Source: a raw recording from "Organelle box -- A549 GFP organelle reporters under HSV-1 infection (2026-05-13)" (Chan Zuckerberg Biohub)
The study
Live A549 human lung adenocarcinoma cells, each well carrying one GFP-tagged organelle marker, are left uninfected or infected with mCherry-tagged herpes simplex virus 1 (HSV-1) at MOI 3 and imaged every 3 h on a spinning-disk confocal.

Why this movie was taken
It is one of 16 infected fields (well B2) for the Golgi marker GOLGA2, alongside 9 uninfected fields (well A2); it was not chosen for what it shows and may be uneventful. Four panels show one field: top left, GFP-GOLGA2 (maximum projection, which may not span the whole cell depth); top right, label-free phase reconstructed from brightfield, one plane; bottom left, the virus's mCherry, which fills infected cells, one plane; bottom right, Hoechst (DNA), one plane. There are 8 frames, at 0, 3, 6, 9, 12, 15, 18 and 21 h after virus was added; 0.352 µm per pixel. Cells can move, divide or detach unseen between frames. Fluorescence is reduced in size and shown at fixed contrast with gamma 0.7; the brightest parts can saturate. Bleaching, drift and focus are uncorrected. Fields of one well may overlap and are not independent replicates.

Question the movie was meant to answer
Do the Golgi marker, cell shape, nuclei and viral mCherry signal change over 21 h after virus is added, and if so when and in which cells?

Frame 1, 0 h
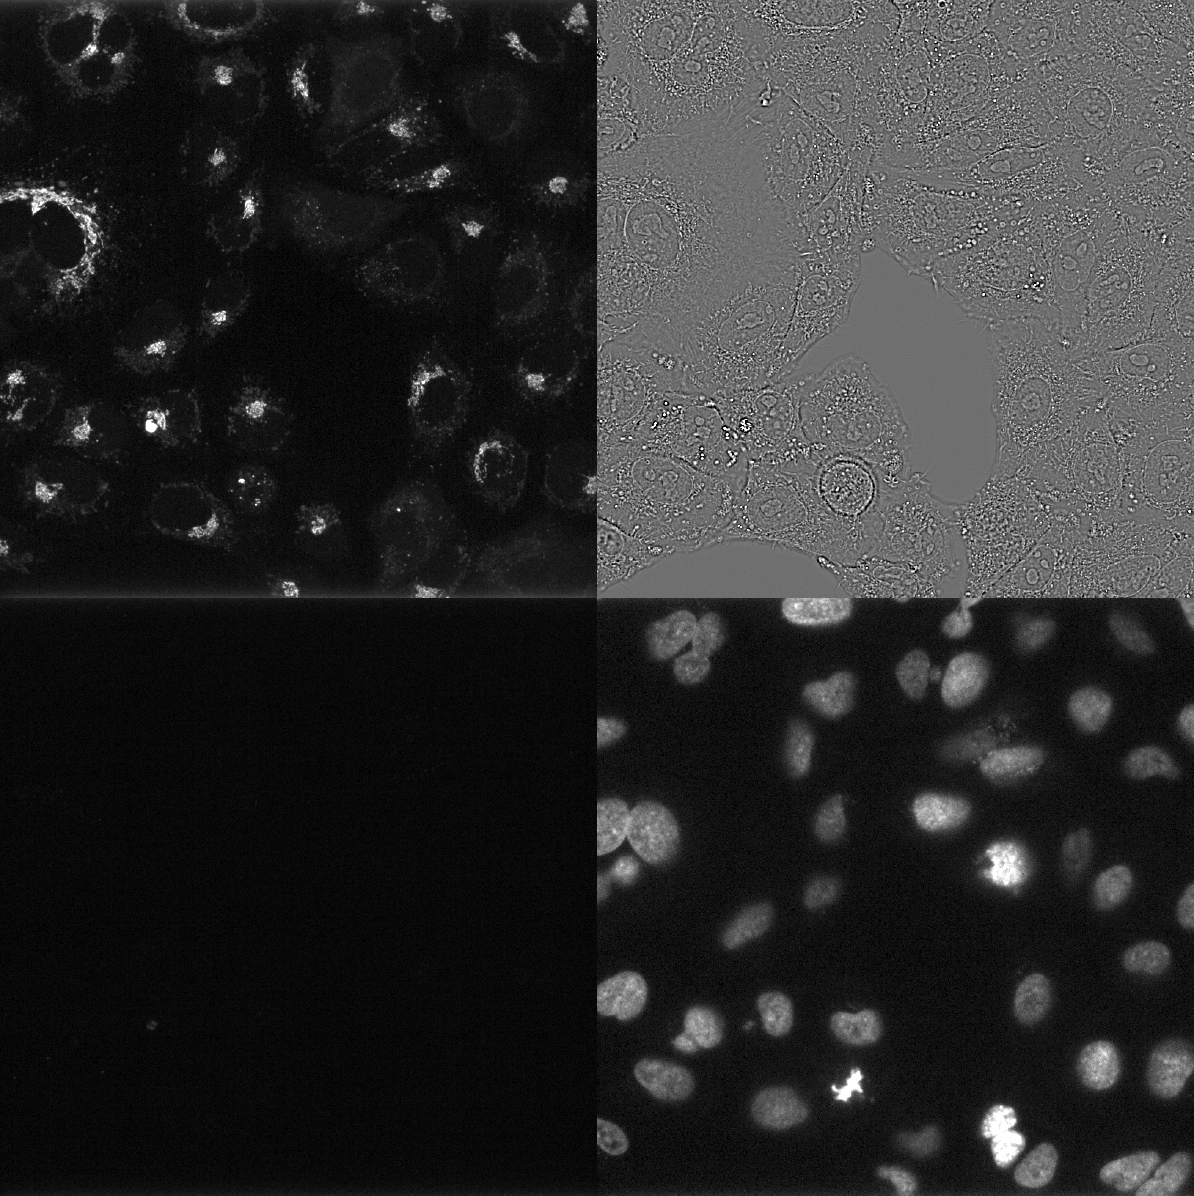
These A549 lung epithelial cells form a nearly confluent sheet, with open gaps that they could still spread into. GOLGA2 (GM130) is a cis-Golgi matrix protein that helps tether vesicles and link stacks into a ribbon, which microtubules normally gather near the centrosome. HSV-1 delivers its DNA to the nucleus, replicates there, and uses Golgi and post-Golgi membranes for glycoprotein processing and final envelopment. In other studies, infection fragments the Golgi, and this experiment asks whether and when that happens here.

At 0 h the cells look uninfected, as expected before viral genes can be expressed: mCherry is essentially absent. Its one faint speck coincides with an unusually bright GFP spot and refractile granules, so it is probably autofluorescence or debris. Most cells hold a compact juxtanuclear Golgi; a giant cell with large paired nuclei has a long ribbon curving around them, and one multinucleate cell gathers its Golgi between nuclei. GOLGA2 brightness varies greatly between cells, and some show only a dim haze.

One rounded cell with condensed chromatin is in mitosis, its Golgi dispersed into puncta, so scattering alone will not prove infection. Two other brightly stained, clumpy nuclei sit in unrounded cells with weak GOLGA2; they may be in prophase or damaged.

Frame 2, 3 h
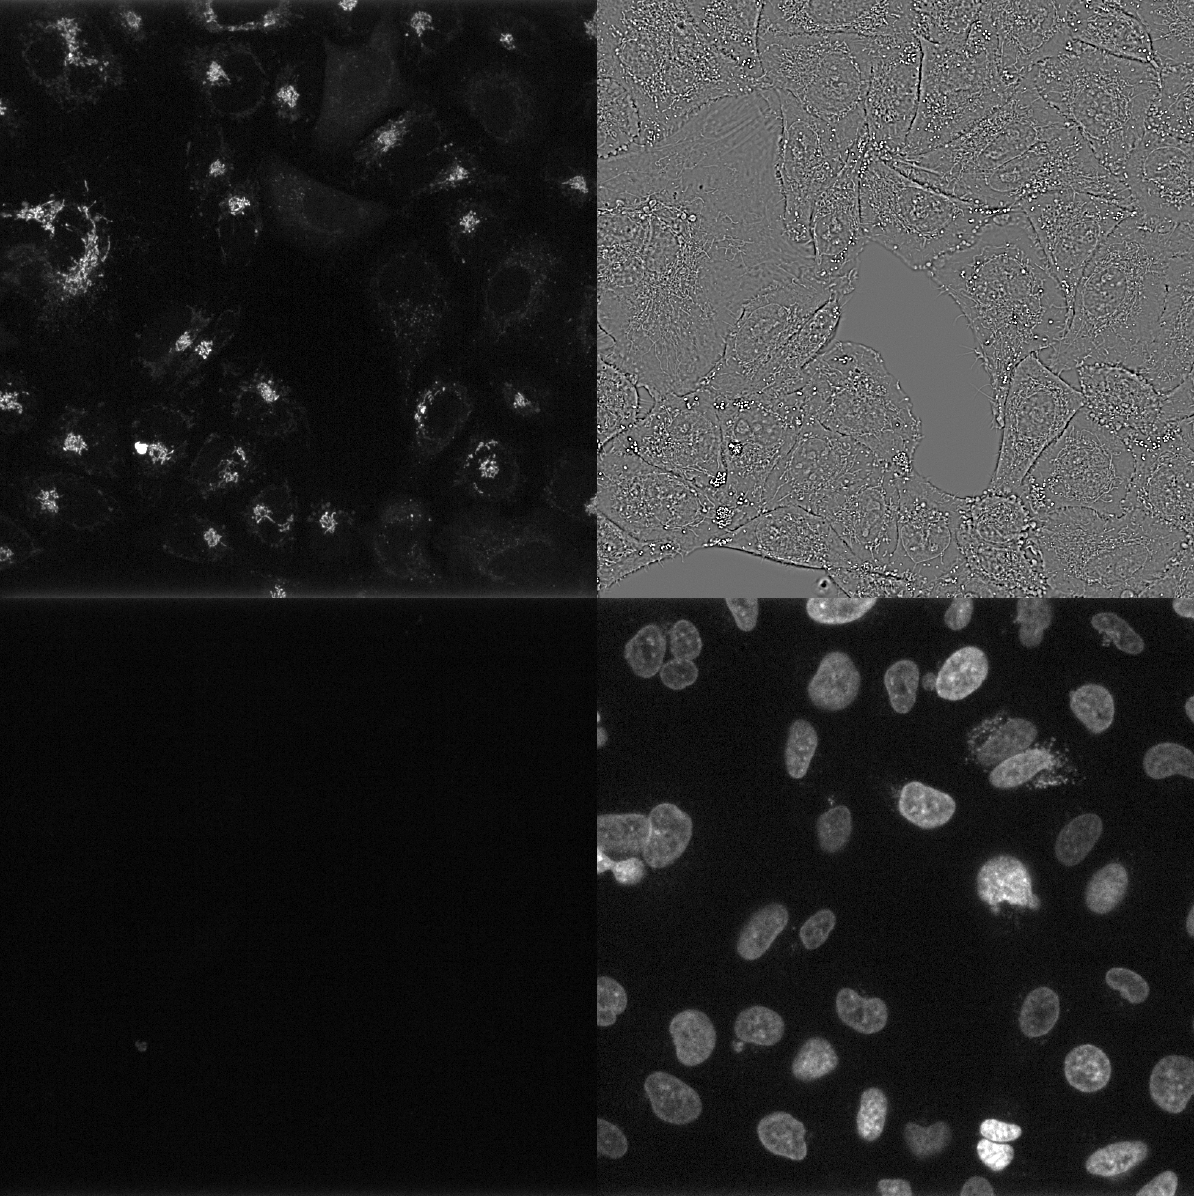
The rounded mitotic cell has completed division despite exposure to virus. It has flattened back into the sheet, and two interphase nuclei lie where its condensed chromosomes were. Each probable daughter has a clustered Golgi beside its nucleus, so the mitotic puncta have apparently reassembled, as expected once mitotic kinases switch off and microtubules regather Golgi membranes.

No cell yet shows clear mCherry. HSV-1 can already be expressing early genes by 3 h in other studies, but the reporter may still need time to accumulate and mature, so this does not rule out entry. Most Golgi remain compact. The giant cell's ribbon has become less continuous, with strands radiating outward, but without mCherry this could be ordinary remodelling.

The two bright, clumpy nuclear structures persist without forming a metaphase plate, which makes prophase unlikely. One is still a single ragged nucleus. The other, two-lobed at 0 h, is now clearly two nuclei separated by a narrow cleft, apparently in adjoining cell bodies; they may be damaged, or poorly decondensed sister nuclei. Hoechst-positive granules beside two neighbouring nuclei, faint earlier, look clearer partly through sharper focus.

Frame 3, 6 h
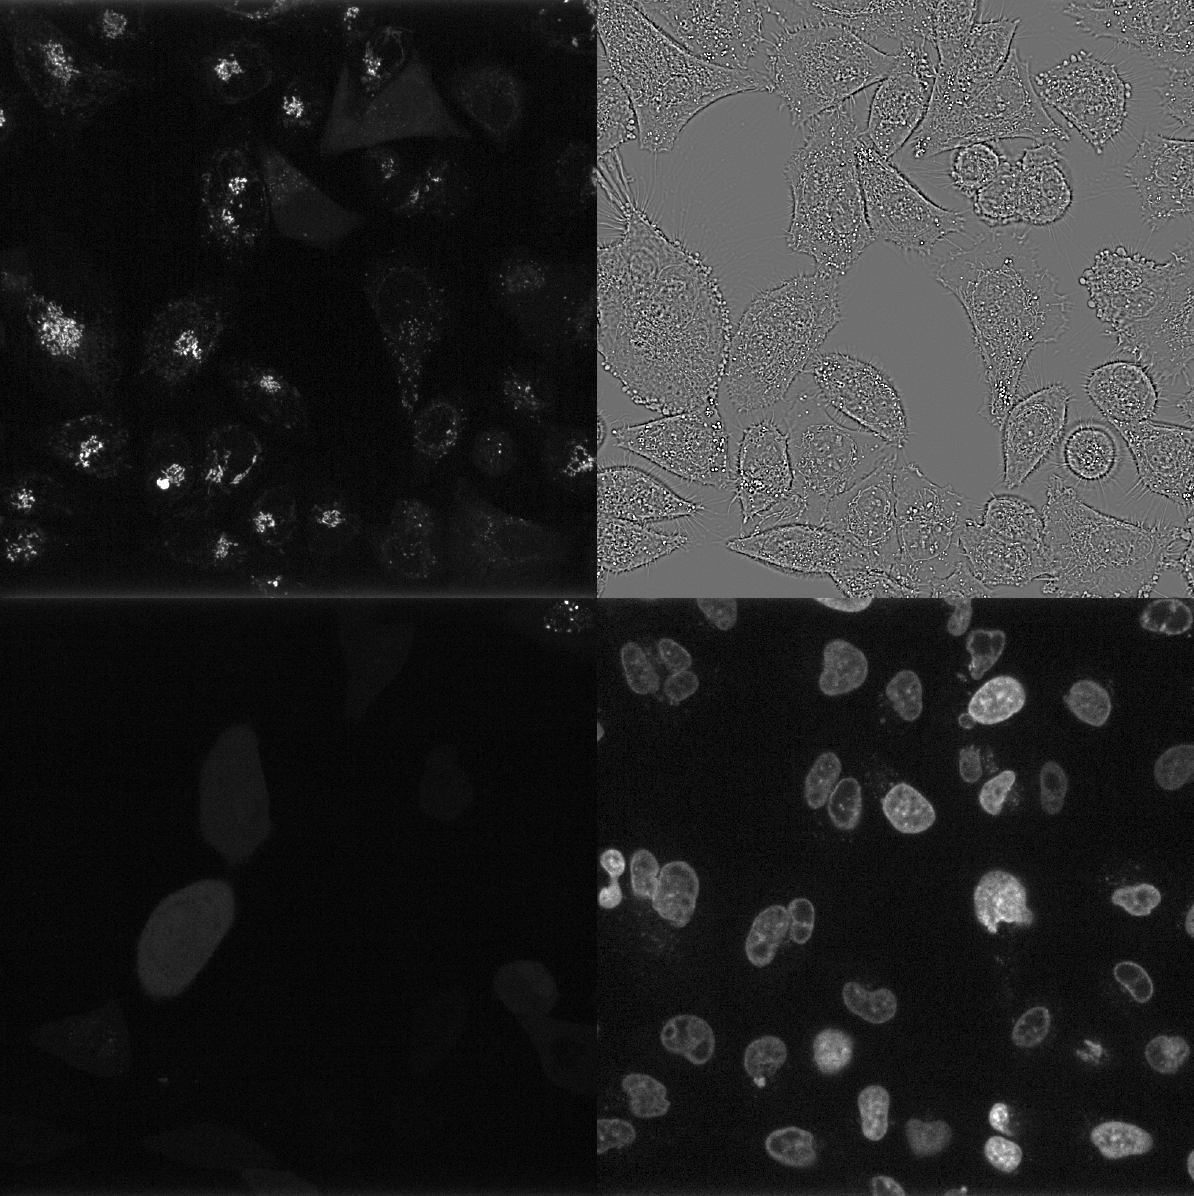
Infection has become visible: several cells now accumulate mCherry, unevenly, as expected if they began viral expression at different times. In many of these cells the nuclei have changed too. Hoechst is pushed into rims and strands around dark spaces, probably because viral replication compartments are expanding and displacing host chromatin.

The sheet has lost cohesion. Cells retract, opening wide gaps and leaving thin fibres, including some with little or no mCherry; they may be at an earlier stage of infection, or responding to neighbours or stress. Two pairs of formerly separate nuclei each now lie inside one mCherry-filled outline. HSV-1 glycoproteins can fuse cells, so this may be early syncytium formation, though overlap is possible.

Golgi responses vary. One paired cell has scattered GOLGA2 clusters, while the brightest keeps a central cluster where two Golgi lay before. The shrunken giant cell's ribbon has collapsed into a granular mass without clear mCherry. A newly rounded cell with condensed chromosomes and dispersed GOLGA2 appears mitotic.

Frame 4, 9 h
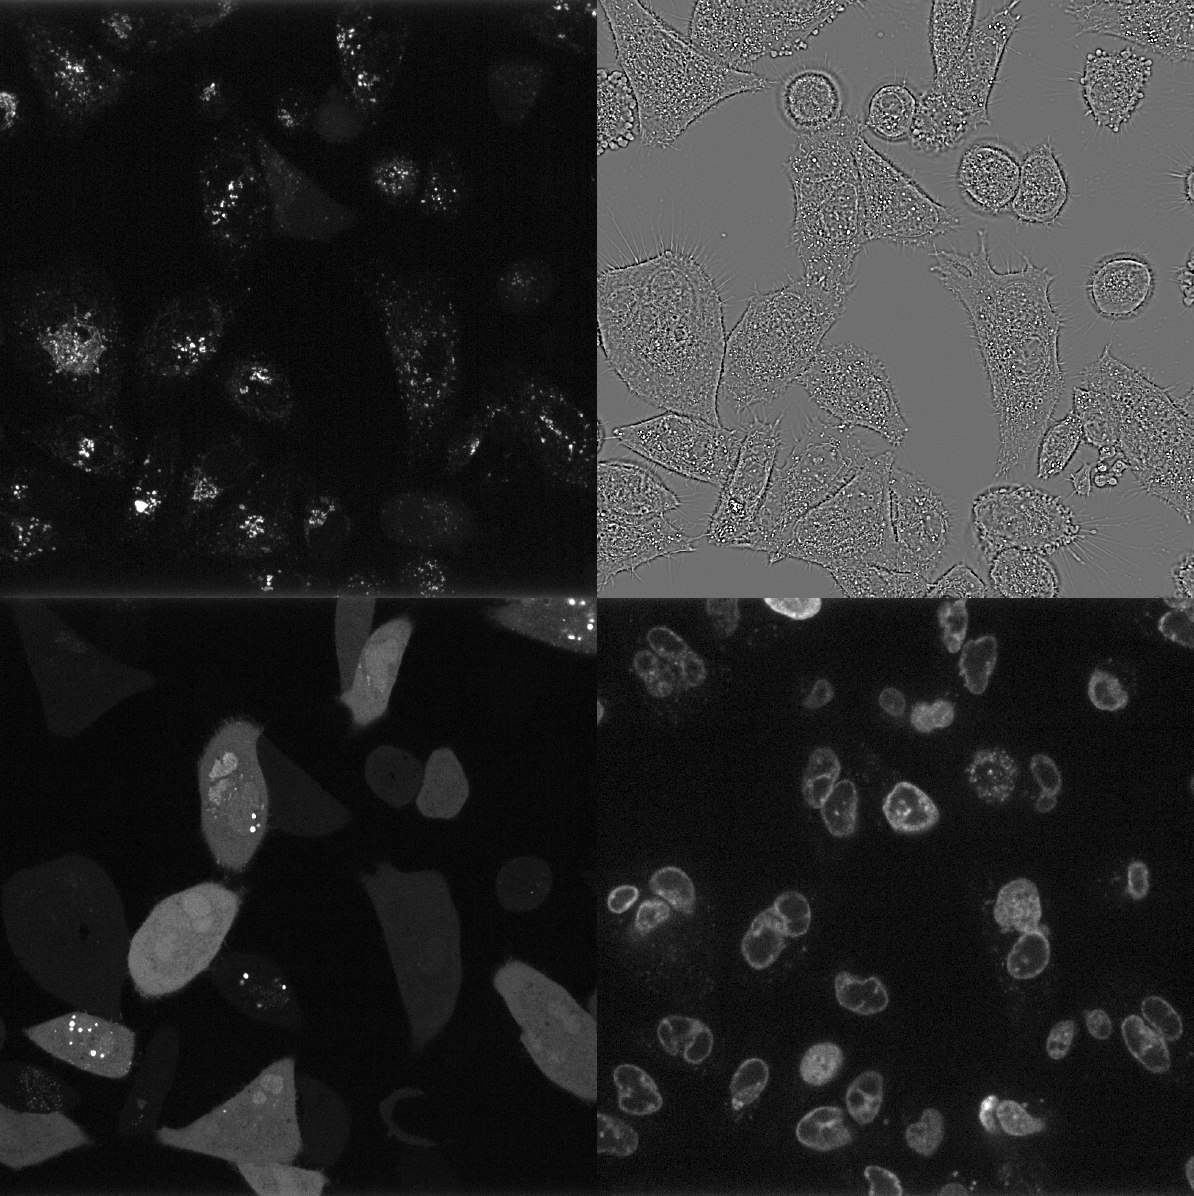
Infection has become widespread: mCherry has risen sharply in cells already positive at 6 h and now appears in many others. The giant cell is faintly positive, so its earlier Golgi collapse may have been an early effect of infection. In several cells mCherry is enriched in nuclear areas where Hoechst is sparse, most strikingly as two intense domains in the upper nucleus of a two-nucleus cell, supporting expanding replication compartments. Others have bright puncta over their nuclei, possibly viral protein assemblies, though aggregates would look similar.

Fusion now looks more likely: two positive cells that were distinct at 6 h apparently share one outline, with adjacent nuclei and a stretched, broken Golgi. A spread cell with GOLGA2 puncta throughout has gained a second nucleus, probably from the cell that touched its tail at 6 h. The mitotic cell has given way to two small interphase nuclei, still without clear mCherry, so it probably exited mitosis.

Golgi break-up has accelerated but does not simply track mCherry: the brightest fused cell's cluster has loosened into clumps that stay central, while a bright, puncta-rich cell beside the giant cell keeps a compact one. Retraction has deepened, with cells covering about 70% of the field against 81% at 6 h. More have rounded, including some with little mCherry, probably as adhesion weakens; one has speckled chromatin, so mitosis or damage is possible.

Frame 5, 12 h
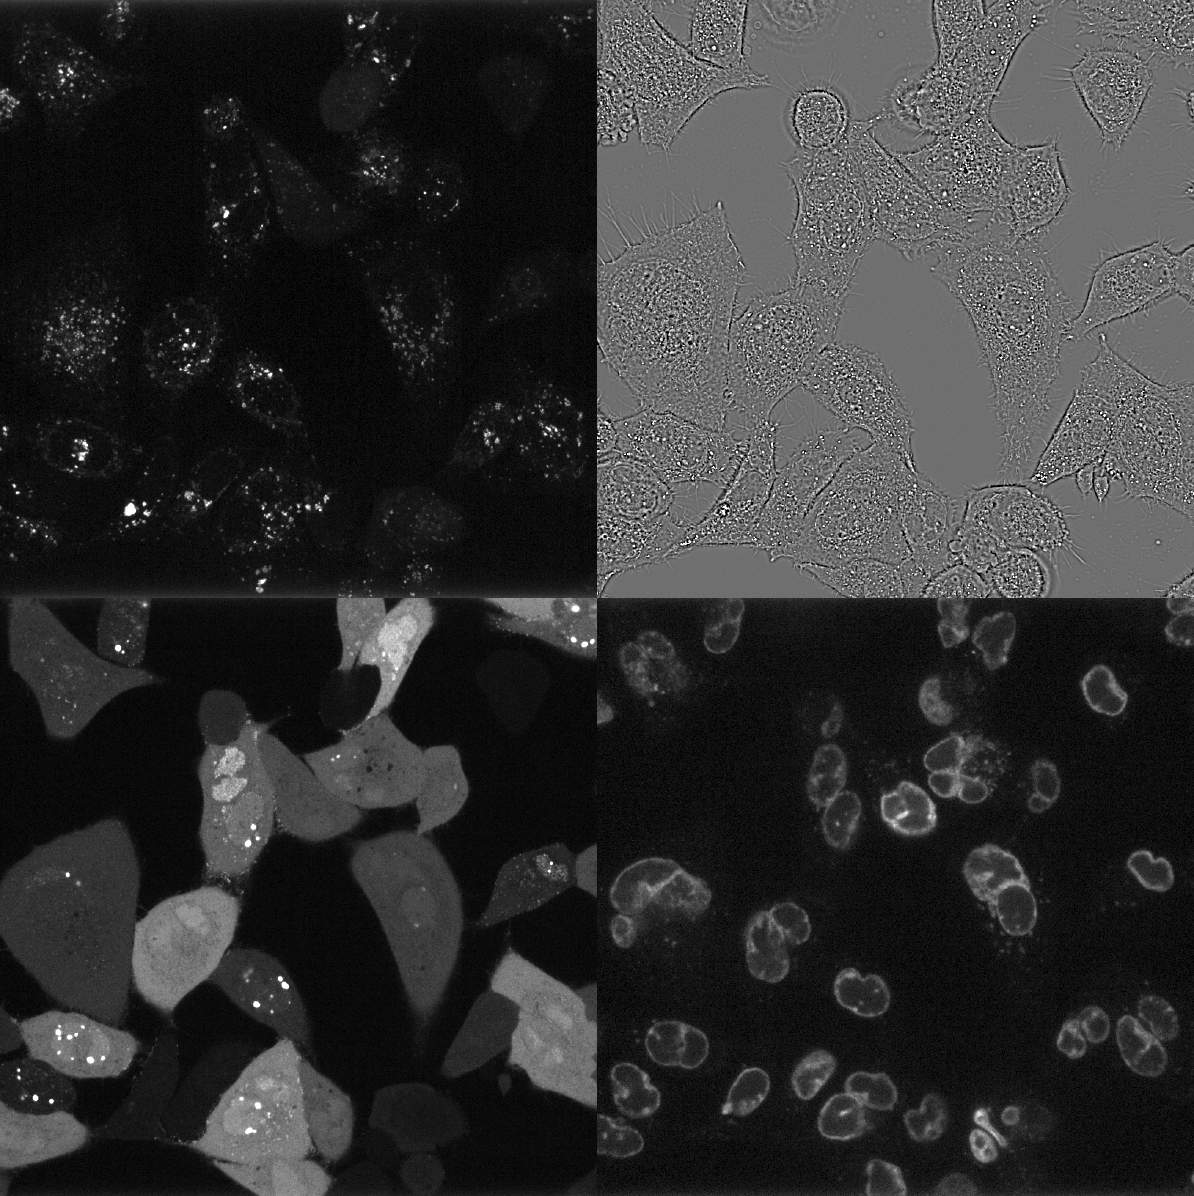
Infection is advancing while some cells recover their spread shape. mCherry has risen in most positive cells and become clear in several dim ones. The two intense mCherry domains in the upper nucleus of the two-nucleus cell persist and still fill its Hoechst-poor spaces, which strengthens the case for replication compartments. Several cells have gained bright puncta.

Several cells that had rounded or retracted have flattened again and touch neighbours, even some now clearly infected, so rounding can be reversible. The recovery is only partial: cells cover about 74% of the field, up from 70% at 9 h but well below 92% at 3 h.

Golgi fragmentation has spread. GOLGA2 fragments are scattered through the brightest fused cell, and the giant cell's granular mass has loosened into scattered puncta. Respreading may contribute, but the ribbons have not reassembled.

The speckled-chromatin cell has respread with several small nuclear profiles, consistent with abnormal mitotic exit, although fusion or nuclear damage could look similar. The two small nuclei left by the 6 h mitosis now lie together inside one dim mCherry-filled outline, so cytokinesis may have failed or the sister cells rejoined. One clumpy nucleus has shrunk into compact, bright pieces, probably a dying cell.

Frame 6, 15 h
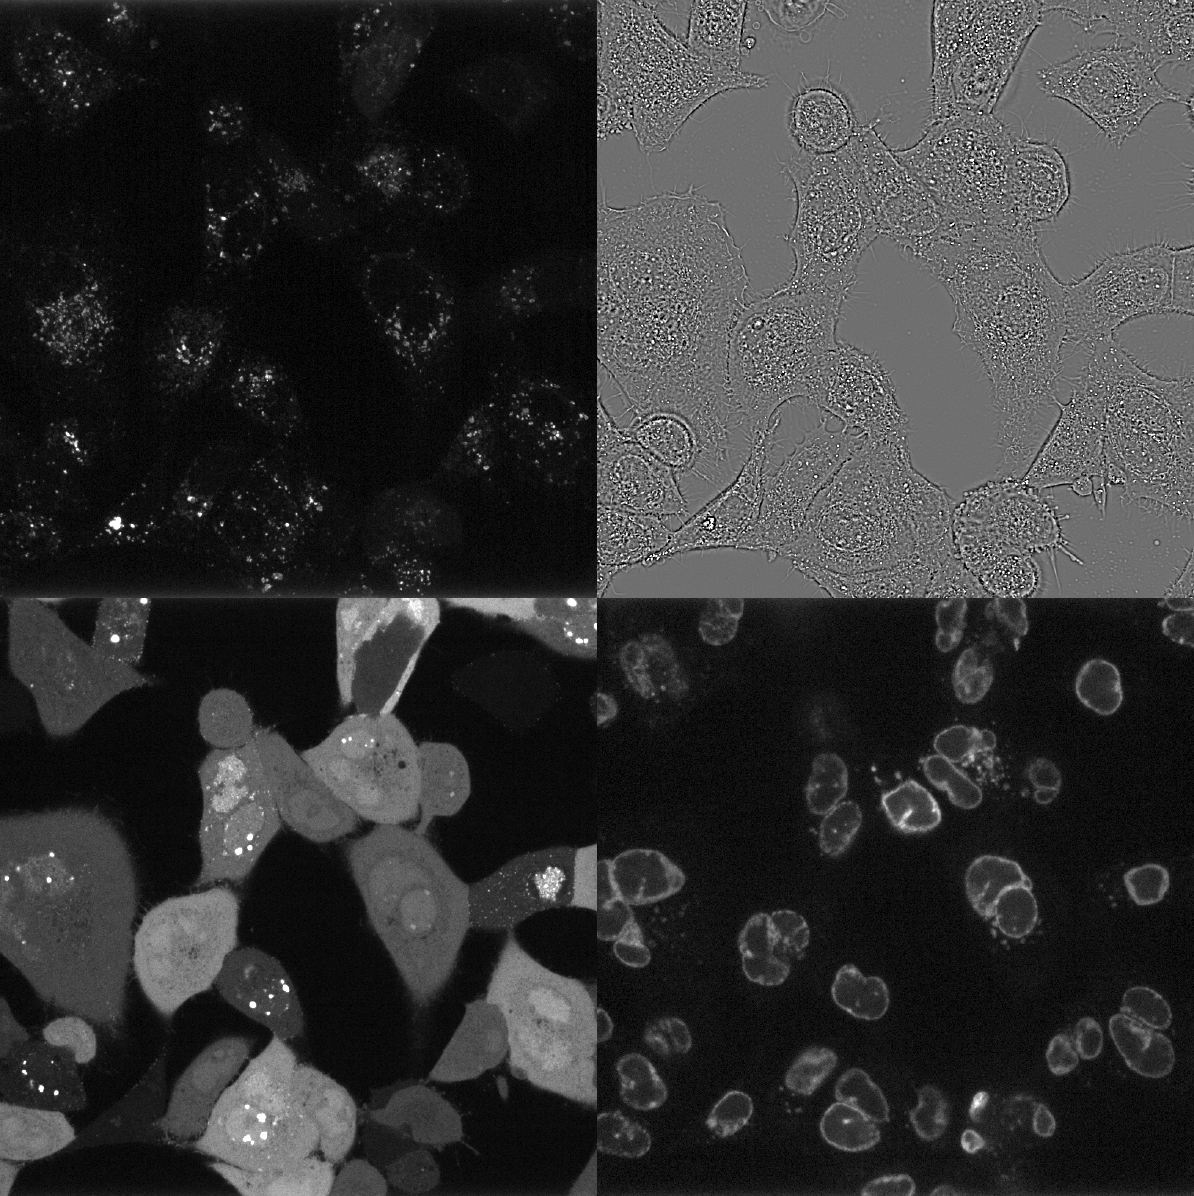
Infection is now becoming more uniform, mainly because late cells are catching up. mCherry rises in the rounded cell, its elongated neighbour and the multinucleate cell with abnormal nuclei, while the bright cell beside the giant cell has roughly levelled off. The giant cell now shows nuclear mCherry enrichment and more puncta, so its infection is no longer in doubt. One spread cell remains very dim, but it is slightly above its surroundings and its Hoechst is confined to a smooth rim, so it is more likely delayed or weakly expressing than uninfected.

Fusion may be continuing: two unequally bright neighbours at the top edge now have similar mCherry and form arms around a dimmer cell, consistent with cytoplasmic mixing but also with overlap.

Golgi break-up has largely run its course: typical GOLGA2 fragments are no smaller than at 12 h. The bright cell beside the giant cell keeps a central group of coarse fragments, and many fragments elsewhere stay near nuclei, so the ribbon is lost without complete scattering.

Most cells stay spread, but one strongly positive, puncta-rich cell beside the giant cell appears to have contracted into a small rounded body, possibly early death.

